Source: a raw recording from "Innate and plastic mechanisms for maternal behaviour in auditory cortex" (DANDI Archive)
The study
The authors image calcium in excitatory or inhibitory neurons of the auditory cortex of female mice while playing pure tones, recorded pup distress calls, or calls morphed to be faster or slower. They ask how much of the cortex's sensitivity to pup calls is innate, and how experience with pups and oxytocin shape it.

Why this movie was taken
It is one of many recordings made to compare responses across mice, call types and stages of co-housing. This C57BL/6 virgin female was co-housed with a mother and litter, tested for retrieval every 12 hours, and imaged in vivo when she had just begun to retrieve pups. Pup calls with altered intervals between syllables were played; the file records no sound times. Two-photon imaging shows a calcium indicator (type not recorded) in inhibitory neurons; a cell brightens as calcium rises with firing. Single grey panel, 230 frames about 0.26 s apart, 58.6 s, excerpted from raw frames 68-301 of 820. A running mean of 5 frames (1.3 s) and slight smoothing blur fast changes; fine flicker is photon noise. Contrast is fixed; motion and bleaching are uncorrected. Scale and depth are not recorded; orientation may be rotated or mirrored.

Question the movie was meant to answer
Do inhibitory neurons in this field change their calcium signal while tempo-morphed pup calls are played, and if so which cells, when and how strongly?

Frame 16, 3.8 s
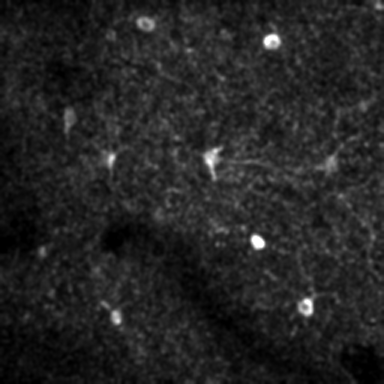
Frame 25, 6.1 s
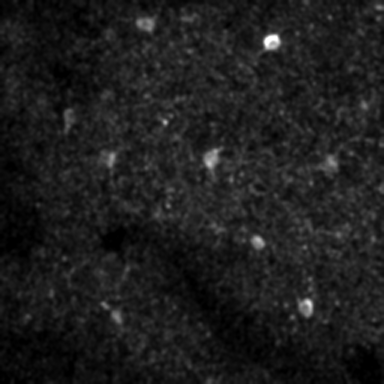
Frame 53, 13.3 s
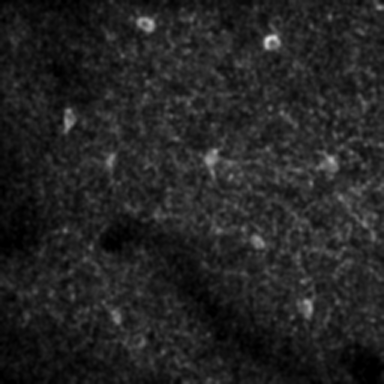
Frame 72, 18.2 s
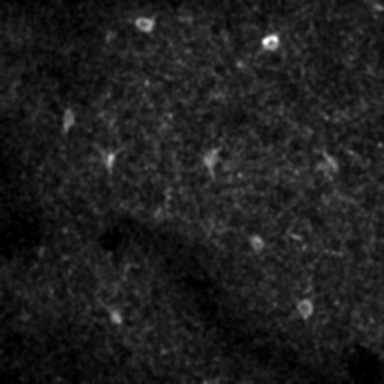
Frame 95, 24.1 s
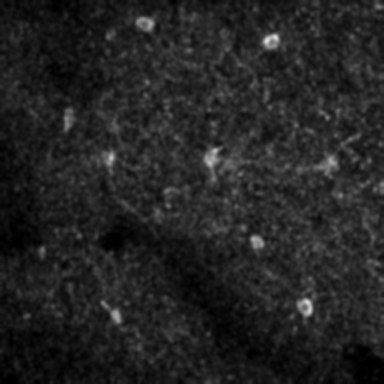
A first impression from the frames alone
Neuropil rises begin close to exact multiples of 40 raw acquisition frames. The six rise onsets in the notes (about 2.6, 12.8, 23.0, 33.3, 43.5 and 53.8 s) average 10.24 s apart, or 40.0 frames. The excerpt starts at raw frame 68 and each movie frame is a 5-frame mean, so these onsets centre near raw frames 80, 120, 160, 200, 240 and 280, give or take a frame or two. Spontaneous up-states, breathing or vasomotion would hardly lock to the frame counter. This points to an acquisition-triggered trial and may recover the missing sound times. The main caution is that the visible build-up, about 1 s, is close to the length of the running mean. A step at a trial boundary, such as a stitched clip or a light or gain change, would be blurred into a similar ramp. The return to baseline over about 2 s, and the opposite sign in some somata, argue against a simple gain change.

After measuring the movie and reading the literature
Background glow often follows a 40-frame clock
In three of six recordings of mouse auditory cortex the diffuse calcium glow between cells rises just after most multiples of 40 camera frames (10.24 s), which probably marks when the unrecorded pup calls were played, but two other mice showed no such lock.

First, what could not be tested. No sound times are stored, there is no silent control, only 234 of 820 frames are available, and the source paper could not be opened. That the clocked event is a pup call is therefore an inference.

What is seen: the glow between labelled inhibitory neurons, from their fine processes and out-of-focus light, rises after 6 of 6 multiples of 40 raw frames. Folding at 40 frames explains 77% of its variance, the best of periods 25 to 60; noise put through the same sliding mean reached at most 56%. The rise begins one to three frames after the mark. Three of nine threshold crossings fall elsewhere, so spontaneous activity is present, and at other thresholds the count is four to six of six.

Other movies give a split answer. A second recording of this mouse (3 to 4 of 5 marks at the three higher thresholds, 2 of 5 at the lowest) and NV47 (5 to 6 of 6) show the same absolute phase, though two rises in the former start four frames early. The naive baseline is suggestive only. NV28 and NV41 show nothing, and a planted response half the size of NV47's would usually have been found there. Pooled over the five unseen movies the predicted phase ranks first, p = 0.00175; crossing counts give 0.001 to 0.023, and without NV47 0.013 to 0.147. The claim holds for three of six movies and two of four mice, no wider. The stack lengths, 820, 1220 and 2020, equal 40n + 20, which fits 40-frame trials.

Instrument causes are unlikely. The image does not jump at the marks, and the change is neither one offset nor one scale factor. The rise is present in every part of the field. The reader's added argument, opposite sign in cell bodies, is weak: no depressed cell passes a phase test, and the brightest pixels fall or rise slightly depending on the window. Neither the sliding mean nor the excerpt start produces the phase, since starts differ modulo 40.

The best reading is one call per 10.24 s at or near raw frames 40, 80, 120 and so on, with neuropil responding where the site is driven: about 0.95 for a clock in this movie, 0.8 that the event is the call, 0.6 that every recording shares it. Biologically this is ordinary. Neuropil that follows sound is established (PMC7269667) and fixed-interval playback is routine (PMC11538960). What remains is a practical lead for reusing the deposit, to be checked against the authors' protocol.

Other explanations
1. Another event on the same clock (rig noise, a sound-triggered arousal or movement): not separable without sound times. About 10%.
2. Stitch, stage jump or refocus at the trial boundary: displacement no larger at the marks (2 movies slightly above elsewhere, 3 below or equal) and signal returns mid-trial. About 2%.
3. Gain, laser or light-leak step: change is neither a uniform offset nor a uniform scaling, and its length and size vary between trials. No out-of-tissue area exists, vessel pixels also rise, and the floor is clipped, so the reader's dark-background test could not be run. About 3%.
4. Spontaneous up-states or vasomotion: present off the grid, and in a single movie a chance lock is only p 0.05 to 0.1 by crossing counts; but a shared phase across movies is unlikely (all-movie pooled p = 0.00025; 0.0001 to 0.003). About 5%.

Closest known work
Nearest opened: PMC7269667 (passages opened), two-photon imaging of auditory cortex in which neuropil signal changes cells' apparent best frequency and adds apparent tonotopic order unless subtracted. Same: neuropil follows sound. Differs: tones and frequency maps, not pup calls; no recovery of stimulus times. Left as new: only the probable stimulus clock of this deposit.
PMC11538960 (passages opened): mouse vocalisation syllables every 5 s under two-photon imaging, 70% of neuropil subtracted. Same: fixed-interval playback. Differs: young mice, neuropil not a result.
PMC7677212 (source, could not be opened): same data.
PMC8387235 (passages opened): cites the source paper, nothing on this. PMC13321355 (passages opened): c-Fos mapping after pup calls. PMC5614559 (not opened): thalamic axons in auditory cortex.

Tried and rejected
Position steps at the marks: none. Uniform gain or offset: rejected by brightness classes, though the sign in the brightest pixels depends on the window. Spatial variance over mean rose 18.8 to 24.8; it mixes fine structure with photon noise, so not used. Could the processing make the lock? A sliding 5-frame mean of noise does not (maximum 0.56 against 0.77). Excerpt starts differ modulo 40 (28, 4, 39, 8, 24, 19), so excerpting does not set the phase; the clips may have been picked for activity, which is unknown. Removing the running mean cannot recover 5-frame periods, so double humps and about 1 frame of onset are unreliable. Not a projection. Somatic suppression: not significant cell by cell.

